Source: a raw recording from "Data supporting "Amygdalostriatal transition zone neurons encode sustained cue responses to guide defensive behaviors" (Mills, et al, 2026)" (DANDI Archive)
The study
The authors image calcium signals of Drd1a- or Drd2-expressing neurons in the amygdalostriatal transition zone (ASt), between the amygdala and the tail of the striatum, in freely moving mice. They ask how these neurons represent threat and reward cues and how this relates to defensive behaviour.

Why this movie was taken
It is one of many recordings from a Pavlovian task with a reward tone and a shock tone, collected alongside unpaired controls and contextual fear conditioning. It shows imaged trial 23 of 30, a reward-tone trial, in male Drd2-Cre mouse J908. One-photon head-mounted Miniscope; calcium indicator not named, brighter when a neuron is active. Left: fluorescence, mostly out-of-focus glow. Right: local change from each pixel's baseline (30th percentile in this clip), smoothed, diffuse background subtracted; active cells are bright spots, paired light and dark edges are residual motion. Motion-corrected by the authors; 3 raw frames averaged per frame, about 0.2 s each; 0 to 28.07 s. Tone starts at 8.8 s (nominally 10 s); mouse in reward port 11.0 to 28.1 s; tracked body speed is highest at about 8.4 to 11.2 s. Reward delivery is not logged. Scale not recorded.

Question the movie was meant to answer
Does the activity of Drd2 neurons in the ASt change around a reward-predicting tone, and if so, in which cells, when and for how long?

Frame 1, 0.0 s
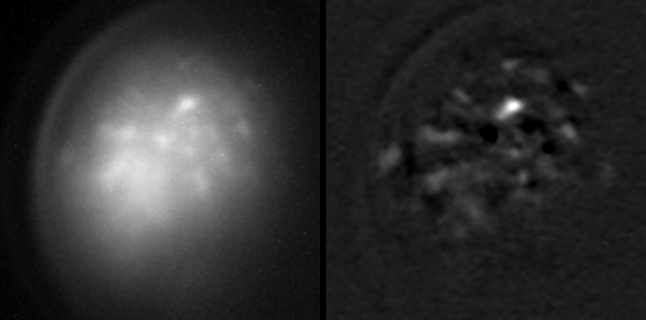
The amygdalostriatal transition zone (ASt) contains mostly striatal-type GABAergic projection neurons, and the Drd2-Cre line should restrict the calcium indicator largely to those expressing the D2 receptor. In the neighbouring tail striatum, such cells rest at hyperpolarised potentials and fire sparsely, needing convergent cortical, thalamic and amygdala input to spike. Dopamine acting on Gi-coupled D2 receptors generally lowers their excitability. Spiking lets calcium in through voltage-gated channels, and the indicator reports this with a decay that outlasts the spikes, so onsets are more informative than offsets. The trial asks whether a reward tone, and the approach to the port that follows, recruits or silences particular cells.

Now, almost 9 s before the tone, the ensemble is already sparsely active. One neuron in the upper part of the imaged population stands well above its baseline and is visible even in the raw fluorescence, so it probably fired just before or during this frame. A few neighbours are weakly raised. Several compact, cell-sized spots sit below baseline, probably neurons quieter now than in most of the clip, though background subtraction could deepen those next to the bright cell. This activity cannot be a response to the coming tone; it shows spontaneous or behaviour-related firing against which any tone response must be judged.

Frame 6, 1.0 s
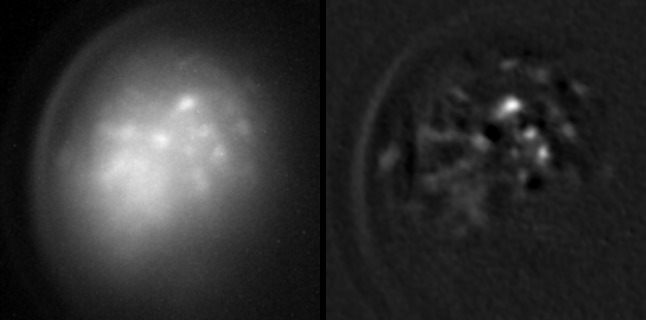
Two more D2 neurons become active together, still almost 8 s before the tone. They lie close to each other, below and to one side of the bright cell, where compact spots sat below baseline at the start. Both are already rising by 0.4 s, within a frame of each other, and both are distinct in the raw fluorescence by 1.0 s. A third, weaker rise appears at about 0.8 s beside the persistent dark spot. Climbs over several frames suggest calcium summing across a few spikes, and the coincidence could reflect shared cortical, thalamic or amygdala input.

The original bright neuron has dimmed slightly, so its spiking has probably thinned or stopped while calcium is cleared slowly. The lens-edge arc strengthens meanwhile, revealing residual motion, so the third rise and the deepening dark spot below the pair are less certain. Recruitment here is spontaneous or behaviour-related, not cue-evoked.

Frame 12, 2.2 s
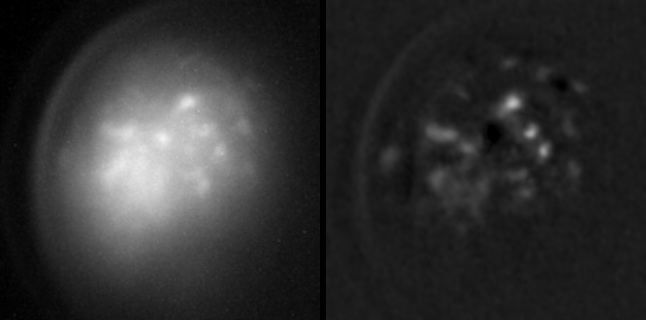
Activity in the D2 ensemble is now shifting between cells, still more than 6 s before the tone. The neighbouring pair peaks around 1.4 to 1.6 s and then eases, the farther cell faster than its partner. The original bright neuron fades steadily, consistent with sparser or no spiking and slow indicator decay. Meanwhile an elongated source on the opposite side of the population, toward the lens edge, climbs from about 1.6 s to 2.2 s and also sharpens in the raw fluorescence. It may be one neuron or two adjacent ones. A compact source between it and the persistent dark spot also rises steeply over the last few frames, with a matching raw spot, probably the start of a burst. Staggered timing suggests these neurons do not all follow one common drive.

The third rise noted at 1.0 s now looks mostly like motion, because it faded along with the lens-edge arc by 1.6 s. The dark spot below the pair has filled in and weak rises stand there at 2.2 s, which could be quiet neurons beginning to fire.

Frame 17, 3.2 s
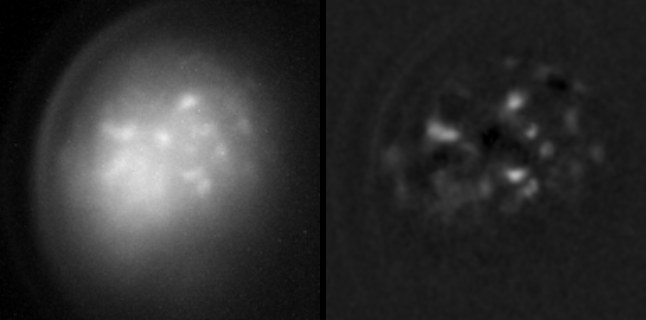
The D2 ensemble hands activity on again, still more than 5 s before the tone. The tentative rises below the earlier pair now prove to be genuine recruitment: one neuron climbs steadily from 2.2 to 3.2 s and an adjacent source rises more weakly. Both sharpen in the raw fluorescence while the lens-edge arc fades, which argues against motion. A ramp this long suggests repeated spikes whose calcium sums, rather than one brief burst.

The earlier pair dims together over the same second, probably as spiking stops or thins and calcium is cleared. Their similar onset and decline fit shared input, though similar indicator kinetics could make the declines look alike. The elongated source is still strengthening at 3.2 s, while the original bright neuron and the compact source beside the elongated one are fading, the latter after a burst that peaked near 2.4 s.

The persistent dark spot overlaps a cell still visible in raw fluorescence, so that neuron may simply be less active now than later in the clip. This rotating activity is the baseline any tone response must exceed.

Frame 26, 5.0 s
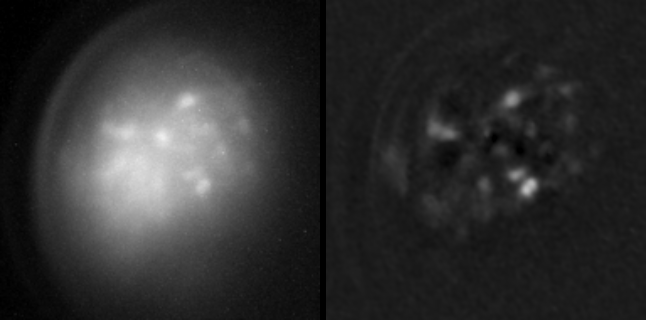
The D2 ensemble again passes activity between adjacent cells, almost 4 s before the tone. Of the two neurons recruited around 2.2 to 3.2 s, the first peaks by about 3.6 s and then dims, while its weaker neighbour climbs, fastest from about 4.0 to 4.8 s, to become the strongest signal. The neighbour also brightens in the raw fluorescence, and its rise continues as the lens-edge arc fades, so it is probably spiking repeatedly. Opposite trends in touching cells argue against tissue motion and against one shared drive. Collateral GABA inhibition, known between striatal projection neurons but considered weak (PMC8445048), could contribute, though differently timed excitatory inputs suffice.

The earlier pair falls toward baseline, its calcium largely cleared. The elongated source declines from about 4.0 s. The original bright neuron also keeps declining, smoothly and with a time constant of about 4 s, so slow clearance may be enough without continued firing. Darkening below the elongated source deepens gradually and outlasts the arc's movement, so displacement alone does not explain it; a quiet cell or subtraction next to a bright source could.

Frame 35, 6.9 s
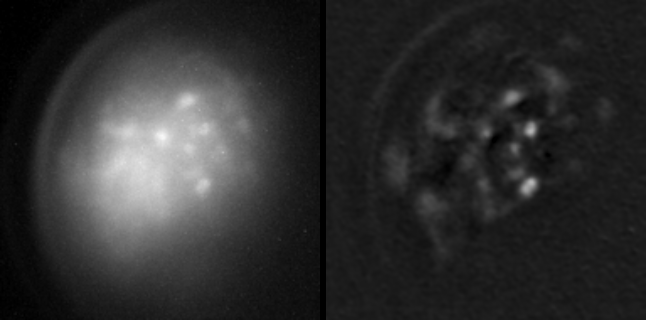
Two D2 neurons fire almost together about 2 s before the tone, so this burst cannot be cue-evoked, and it also precedes the logged speed peak, while the mouse is nearly still. The upper one is the nearer cell of the pair active at 1 s, now firing a second time from about 6.3 s. The other, which emerges by 6.9 s from a spot below baseline, is a different neuron on its opposite side, while the first partner stays quiet. Both sharpen in the raw fluorescence. A neuron that fires with different neighbours on two occasions gives little support to one fixed shared input.

Below them, the strongest neuron peaks near 5.7 to 5.9 s and then eases, while its neighbour keeps dimming as calcium clears. A source near the margin away from the lens edge fires a short burst around 5.9 s, and another close to it rises more slowly from about 5 s. The elongated source also weakens.

A bright edge appears beside the persistent dark spot from about 6.1 s. It stays after the frames are realigned, so displacement alone does not explain it, and it may be a neuron there starting to fire.

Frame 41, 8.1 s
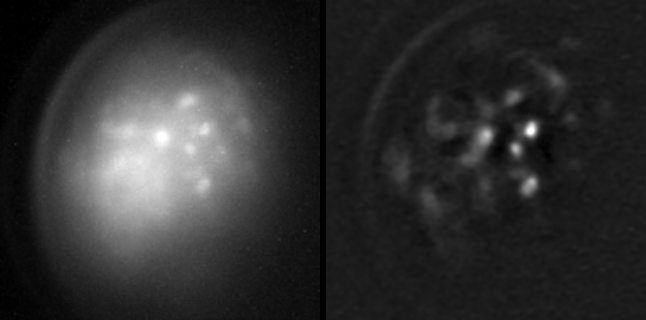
The burst in the neighbouring D2 pair builds into a stronger signal, and a second site is recruited just before the tone. The upper neuron of the pair climbs through about 7.7 s and holds near its peak, probably still spiking. Its partner peaks at about 7.5 to 7.7 s, then eases, so shared input may have started them together without setting equal duration.

From about 7.5 s, an elongated central source rises steeply, growing out of the bright edge beside the persistent dark spot. It is not the elongated source active around 3 s, which lies nearer the lens edge and is still weak. Its compact end also brightens in the raw fluorescence, supporting real firing. The dimmer end rises at about the same time, consistent with a second co-active neuron, a proximal dendrite or out-of-focus signal.

The slow source near the margin away from the lens edge reaches its peak, while the original bright neuron and the lowest active cell ease. This onset about 1 s before the tone cannot be cue-evoked, but it shortly precedes the fast movement, so arousal or movement preparation is possible. Both cells and the central source will enter the tone already elevated.

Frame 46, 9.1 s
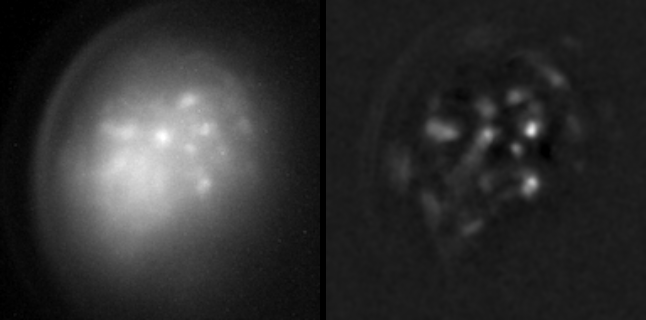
Two more D2 sources become active just before the tone at 8.8 s, so the first frames of sound provide no clear cue response. A rounded source between the central elongated one and the original bright neuron rises from 8.1 to 8.5 s, then eases, consistent with a brief burst. The elongated source on the lens-edge side, which fired around 3 to 4 s, strengthens again from about 8.1 to 9.1 s, reaching roughly two-thirds of its first peak. It also sharpens in the raw fluorescence while the lens-edge arc fades, so it probably reflects renewed firing. Because it fired earlier without any sound or fast movement, its return near the start of movement at 8.4 s need not mean a link to either.

The central elongated source and the lower cell of the neighbouring pair decline from before the tone, so calcium clearance suffices without cue-driven inhibition. The pair's upper cell stays high. One weak source at the lower edge emerges by 8.9 to 9.1 s; its timing fits the tone, but movement remains an alternative.

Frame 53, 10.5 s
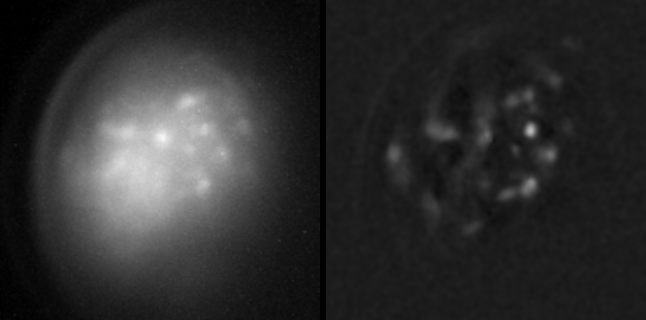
After tone onset, D2 neurons are recruited and quieten at different times, so there is no uniform cue response. Beside the lowest active cell, an elongated source not active earlier in the clip rises from about 9.1 to 9.3 s, 0.3 to 0.5 s after sound onset, peaks by 9.5 to 9.7 s and then eases, consistent with a short burst. The weak lower-edge source peaks around 9.5 s and fades in the same way. A source near the lens edge rises from about 9.3 to 9.5 s, peaks near 10.1 s and outlasts the arc.

A dark spot over the farther cell of the first pair fills in from 9.5 s, and a signal beside it climbs from about 9.7 to 10.5 s with a matching raw spot. Its centre is offset from that cell, so it is probably a touching neuron beginning to fire.

The central elongated source and the lower cell of the later pair keep dimming, probably through calcium clearance, while the upper cell eases but stays strongest. The diffuse tissue glow also falls by about 3% between 8.3 and 10.5 s, which could mean less activity in neuropil and out-of-focus cells or a slight focus change. Recruitment fits the tone, but the mouse is moving fast before port entry, so approach could equally drive it.

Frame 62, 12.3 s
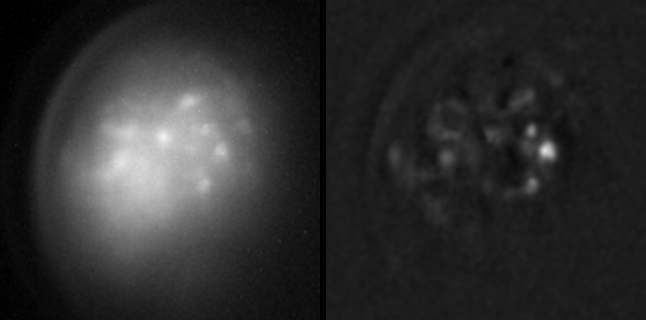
Port entry at 11.0 s falls within a handover between two touching D2 neurons. The one that began to rise during approach reaches its peak at about 11.1 s and then fades. Its neighbour, the farther cell of the pair that fired at 1 to 2 s, starts at about 11.1 to 11.3 s and climbs steeply to become the strongest signal by 12.1 to 12.3 s. The brightest point moves from one to the other with little change in the lens-edge arc, and the second cell also sharpens in the raw fluorescence, so this is probably two neurons firing in sequence rather than one accelerating ramp.

A rounded source below the elongated lens-edge one appears by 11.7 s and is clear by 12.1 s, also brightening in the raw fluorescence. The upper cell of the later pair, the lowest active cell and its neighbour dim gradually, so calcium clearance suffices.

The first neuron's rise follows the tone and ends at port entry, so tone or approach could drive it. The second starts as fast movement ends, so speed fits poorly; port contact, reward expectation or consumption remain possible, since reward delivery is unlogged. It has already fired once without the tone, so it is not specific to the cue.

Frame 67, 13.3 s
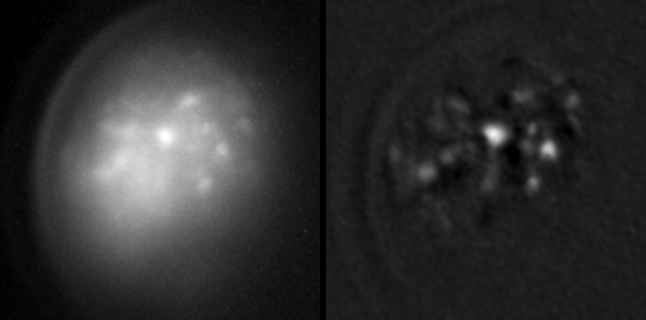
About 1.5 to 2.3 s after port entry, a central D2 neuron takes over as the strongest in the ensemble. It climbs steadily from 12.5 to 13.3 s and brightens clearly in the raw fluorescence, so it is probably spiking repeatedly and summing calcium. It overlaps the central source that fired from about 7.5 s, but its centre lies over half a cell width away and the faint process-like signal that rises with it runs in a different direction, so it is probably a separate neuron. That process could be a proximal dendrite, a co-active neighbour or out-of-focus signal.

A lens-edge-side source below the recently recruited rounded one rises from about 12.3 s through 13.3 s, while the rounded one dims. The previously strongest cell eases, and the later pair's upper cell keeps fading. At the opposite margin a compact source fires a brief burst peaking at 12.9 s, with a matching raw spot.

The central neuron starts about 3.5 s after the tone and after fast movement has ended, so in-port behaviour fits its timing better than tone onset does. The deepening darkness beside it could be a subtraction effect rather than inhibition.

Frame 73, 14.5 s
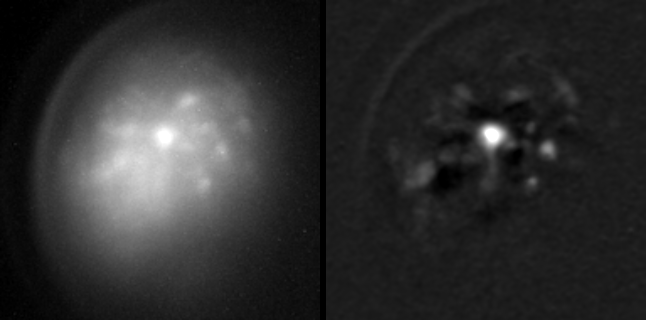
One central D2 neuron now dominates the ensemble 2.3 to 3.5 s after port entry, probably through continued spiking that adds calcium faster than the cell clears it. Its centre exceeds the display range from about 13.5 s, but its saturated area keeps widening to 14.5 s in both the change signal and the raw fluorescence, so the rise probably continues to the end of this interval and is not just a subtraction effect. The narrow signal below it becomes more continuous with the cell body, which favours a proximal dendrite, but its far end does not keep brightening and could still be a separate or out-of-focus source.

The formerly strongest neuron and the cell below it dim gradually, as calcium clearance would predict. The lens-edge-side source broadens by 14.3 to 14.5 s as the lens-edge arc returns, so motion probably contributes. Darkening around the central cell deepens as that cell brightens, so it is poor evidence of lateral inhibition.

The long ramp while the mouse is in the port fits reward expectation or consumption, but not fast locomotion; this trial cannot separate them.

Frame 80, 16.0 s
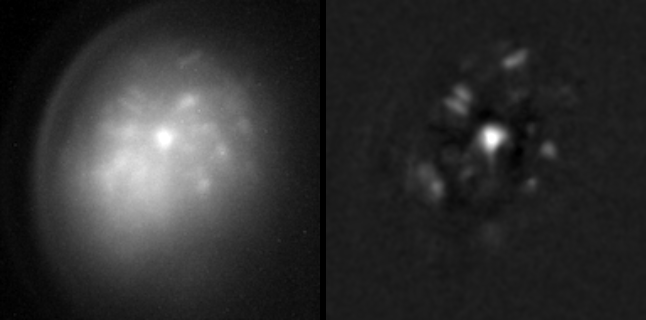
About 4 to 5 s after port entry, the D2 ensemble widens again as the dominant central neuron passes its peak. That neuron is largest at about 14.9 s and declines from about 15.1 s, probably as spiking thins enough for calcium clearance to overtake it; its centre stays beyond the display range, which hides the early part of this fall. The narrow signal tapering from its cell body persists while the broader patch at its far end fades, favouring a proximal dendrite plus a separate or out-of-focus source.

Two touching elongated sources above it are recruited in sequence: the upper climbs to about 15.5 s, the lower mainly from 15.5 to 16.0 s, so they are probably separate neurons. A source near the upper margin ramps throughout, having begun to rise by 14.5 s, and sharpens in the raw fluorescence. A compact cell emerges beside the broad lens-edge-side source from about 15.0 s, with a matching raw spot.

These staggered onsets lag the tone by over 5 s, fitting in-port behaviour or ongoing spontaneous turnover better than a direct response to tone onset.

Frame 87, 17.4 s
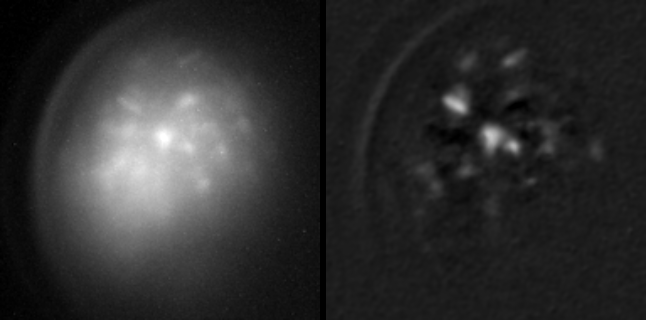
Between 5 and 6.4 s after port entry, the D2 ensemble hands activity on again: the dominant central neuron keeps falling, probably as its spiking thins and calcium is cleared. A compact neuron touching it appears by 17.0 s and climbs quickly to 17.4 s, also standing out in the raw fluorescence. It is the lower cell of the pair that fired just before the tone, now bursting again, while its former upper partner stays quiet. A cell that can fire without its earlier partner does not depend on one input shared by both. It emerges where darkness flanked the central cell, supporting the view that this darkness was a poor sign of inhibition.

Of the two touching elongated sources, the lower keeps brightening while the upper fades, strengthening the case for separate neurons with different drive. A weaker source near the upper margin rises from about 16 s, and faint sources on the side away from the lens edge also rise, with matching raw signals.

The lens-edge arc strengthens from 16.6 s, so the dark slit near the original bright neuron is probably partly motion. With the mouse still in the port, this turnover does not identify a tone response.

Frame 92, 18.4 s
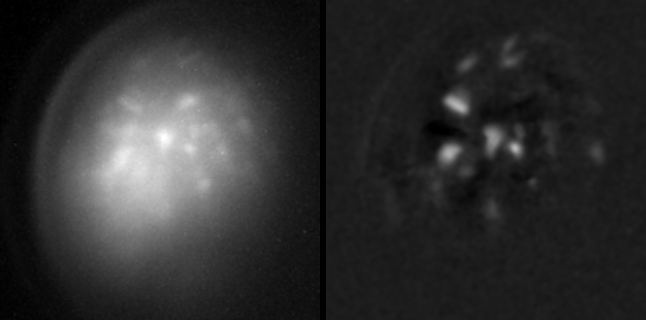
Between 6.4 and 7.4 s after port entry, the D2 ensemble recruits another neuron, on the lens-edge side of the still-fading central cell, at or next to the place where a rounded source rose near 12 s. It is faint by 17.6 s, climbs in every frame and is among the strongest by 18.4 s. Its matching growth in the raw fluorescence while the lens-edge arc fades argues for repeated spiking that sums calcium, rather than displacement. A weaker source beside it, toward the central cell, peaks at about 18.0 s and fades, consistent with a brief burst.

The compact neuron touching the central cell peaks around 17.8 to 18.0 s and then eases, fitting a short burst followed by calcium clearance. The lower of the two elongated neurons stays high, probably still firing. At the upper margin a second source emerges from about 18 s beside the existing one, perhaps another neuron.

The dark slit near the original bright neuron weakens with the arc, confirming motion as a major contributor. The dark patch above the new neuron instead deepens as that neuron brightens, while the raw fluorescence there does not fall, so subtraction remains likelier than inhibition. This onset, almost 9 s after the tone began, is too late for a direct response to tone onset.

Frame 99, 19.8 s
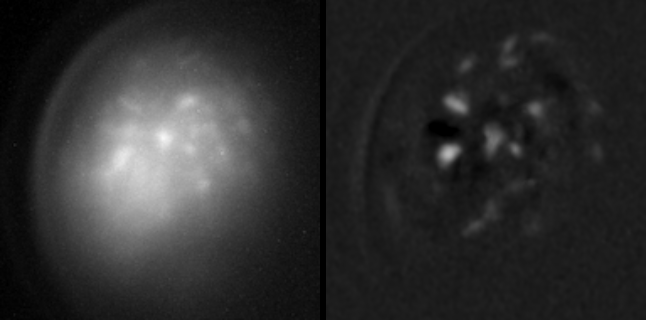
Between 7.4 and 8.8 s after port entry, activity in the D2 ensemble turns over again. The neuron recruited on the lens-edge side of the central cell climbs to a peak near 18.8 to 19.0 s, then eases while remaining strongest, probably because spiking thins and calcium clearance catches up. The central cell, the compact neuron touching it and the lower elongated neuron dim gradually, consistent with clearance.

A rounded source beside the original bright neuron is faint at 19.0 s and rises steadily to 19.8 s, probably a newly firing cell. The narrow lower-edge source that fired just after tone onset rises again by 19.0 s, before the lens-edge arc strengthens and with a matching raw signal, so its earlier burst was not unique to the start of the sound. The fainter band beside it emerges later with the arc and is less certain.

The dark patch above the strongest neuron stays deep as that neuron eases, and it lies where the lens-edge-side elongated source fired around 3 and 9 s. Raw fluorescence there falls slightly as well, so a relatively quiet neuron now explains it better than subtraction alone. If the nominal 10 s is the tone's duration, these onsets fall near its end, but similar turnover occurred before the tone.

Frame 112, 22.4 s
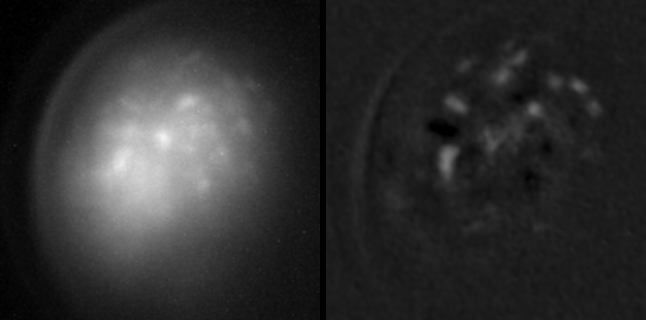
Between 8.8 and 11.4 s after port entry, the D2 ensemble shifts toward cells at its upper margin and at the margin away from the lens edge. Along that far margin, three neighbouring compact sources rise gradually, two of them from about 19.8 to 20.2 s, and are distinct by 21.6 to 22.0 s; one of them had fired just before the tone. Two sources near the upper margin also strengthen through 21.6 s as the earlier ones there fade, probably newly firing neurons. The rises match the raw fluorescence and remain after realignment, so displacement does not account for them.

The strongest neuron keeps dimming, but a signal directly below it emerges by 21.6 s and rivals it by 22.4 s. A touching neuron fits this separate time course better than a dendrite of a fading cell.

The rounded source peaks around 20.4 to 20.6 s and the lower-edge source around 20.6 s; both then ease. The central and compact cells continue to clear calcium. The late diffuse band beside the central cell could be out-of-focus signal or motion.

If the tone lasted 10 s, this turnover outlasts it.

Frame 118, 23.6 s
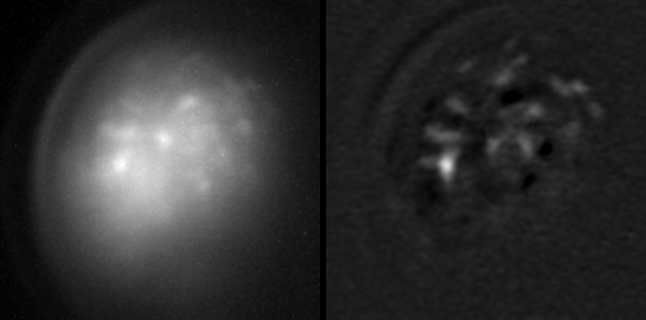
Between 11.4 and 12.6 s after port entry, one D2 neuron again becomes dominant: the cell just below the fading, formerly strongest one. Its signal climbs from 22.6 s to 23.6 s and contracts to a compact lower peak, with a matching sharp spot in the raw fluorescence, so it is probably spiking repeatedly. Growth while the upper part does not keep pace supports two touching neurons.

Just above them, the dark patch fills in from about 22.6 s and gives way to an elongated bright source by 23.2 to 23.6 s, also clearer in the raw fluorescence. This is the lens-edge-side elongated source that fired near 3 and 9 s, now active a third time, so the patch marked a relatively quiet neuron; motion exaggerates the swing at most partly, because the change remains after realignment. A source between this group and the central cell fires a brief burst near 22.8 s. The arched signal beside the central cell is less certain, as the lens-edge arc fades and reverses over the same second.

The lower elongated neuron above and the far-margin sources ease slightly. With the mouse still in the port, this late recruitment cannot be tied to tone onset.

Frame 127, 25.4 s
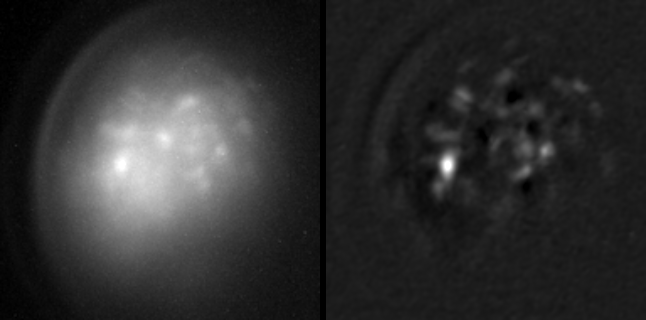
Between 12.6 and 14.4 s after port entry, the D2 ensemble brings several earlier cells back while the dominant neuron keeps building calcium. The curved source below the central cells proves to be two neurons in sequence: one that fired around 3.5 s bursts again and peaks at about 24.2 s, and an adjacent cell, not clearly active before, then climbs through 25.4 s. A compact neuron follows where a dark spot had been: the darkness is gone by 24.6 s, and the cell brightens to 25.4 s. It is the farther cell of the pair from 1 s, which also fired after port entry, so this is its third event. All sharpen in the raw fluorescence, so they are probably firing, and the dark spot most likely marked a relatively quiet neuron.

The dominant neuron becomes brighter and more compact, consistent with continued spiking. A weak source below it rises from about 24.4 s to 25.4 s, where a compact cell had fired near 16 s, so a separate neighbour is likelier than a dendrite. The upper of the two touching elongated neurons also begins to rise again from about 25 s. These onsets, 15 s or more after tone onset, fit continuing turnover or in-port behaviour.

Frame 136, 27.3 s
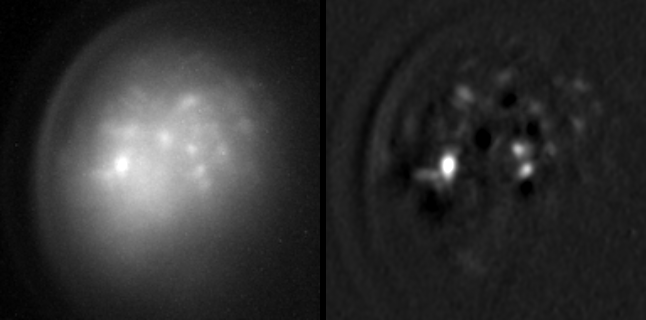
Between 14.4 and 16.3 s after port entry, activity passes among adjacent D2 neurons on the far side of the central cell, while the dominant neuron goes on brightening, probably through continued spiking. A compact cell between the curved source and the recently active neuron rises from about 25.6 s, peaks near 26.7 s and then eases slightly, with a distinct raw spot. It is the cell that burst before the tone and again near 18 s, so it now fires a third time, over 16 s after tone onset. The newer neuron in the curved source tightens and brightens through 27.3 s, while the recently active neuron fades as its calcium clears. Such different courses in near neighbours argue against one shared drive.

A narrow signal extends from the dominant neuron toward the lens edge from about 26.7 s and is visible in the raw fluorescence. It switches on within a few frames while the dominant neuron has been rising for seconds, and it survives realignment, so another cell is likelier than a dendrite, although the lens-edge arc also strengthens. A dark spot deepens from about 26.3 s where the pre-tone central source fired, so a relatively quiet neuron is plausible, though active inhibition is not shown.

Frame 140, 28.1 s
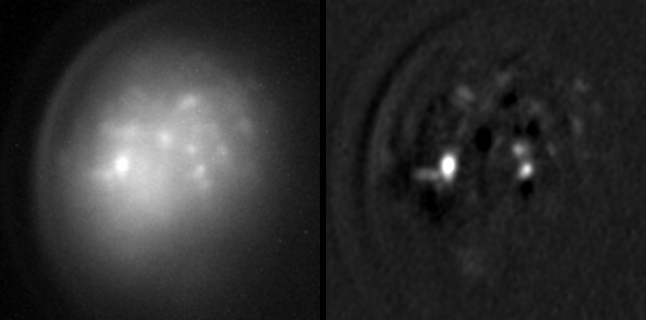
In the last second of the clip, about 16.3 to 17.1 s after port entry, the D2 ensemble recruits no clear new cell. The dominant neuron is at its highest and its bright area still widens slightly; because its centre exceeds the display range, a true plateau cannot be told from a slow continued rise, but either implies spiking that matches or outpaces calcium clearance. The newer neuron in the curved source also keeps climbing to the last frame, while the compact cell above it dims steadily from 27.3 to 28.1 s, as expected when a short burst ends. Sources near the upper margin fade slightly. The narrow signal beside the dominant neuron stays elevated.

Over the whole trial, small, changing sets of neurons were active for one to several seconds before, during and after the tone's onset, and several fired two or three times with different neighbours. Some rises coincided with approach or port entry, but none is distinctive enough to call cue-evoked. A consistent response in particular cells would need alignment across many trials.

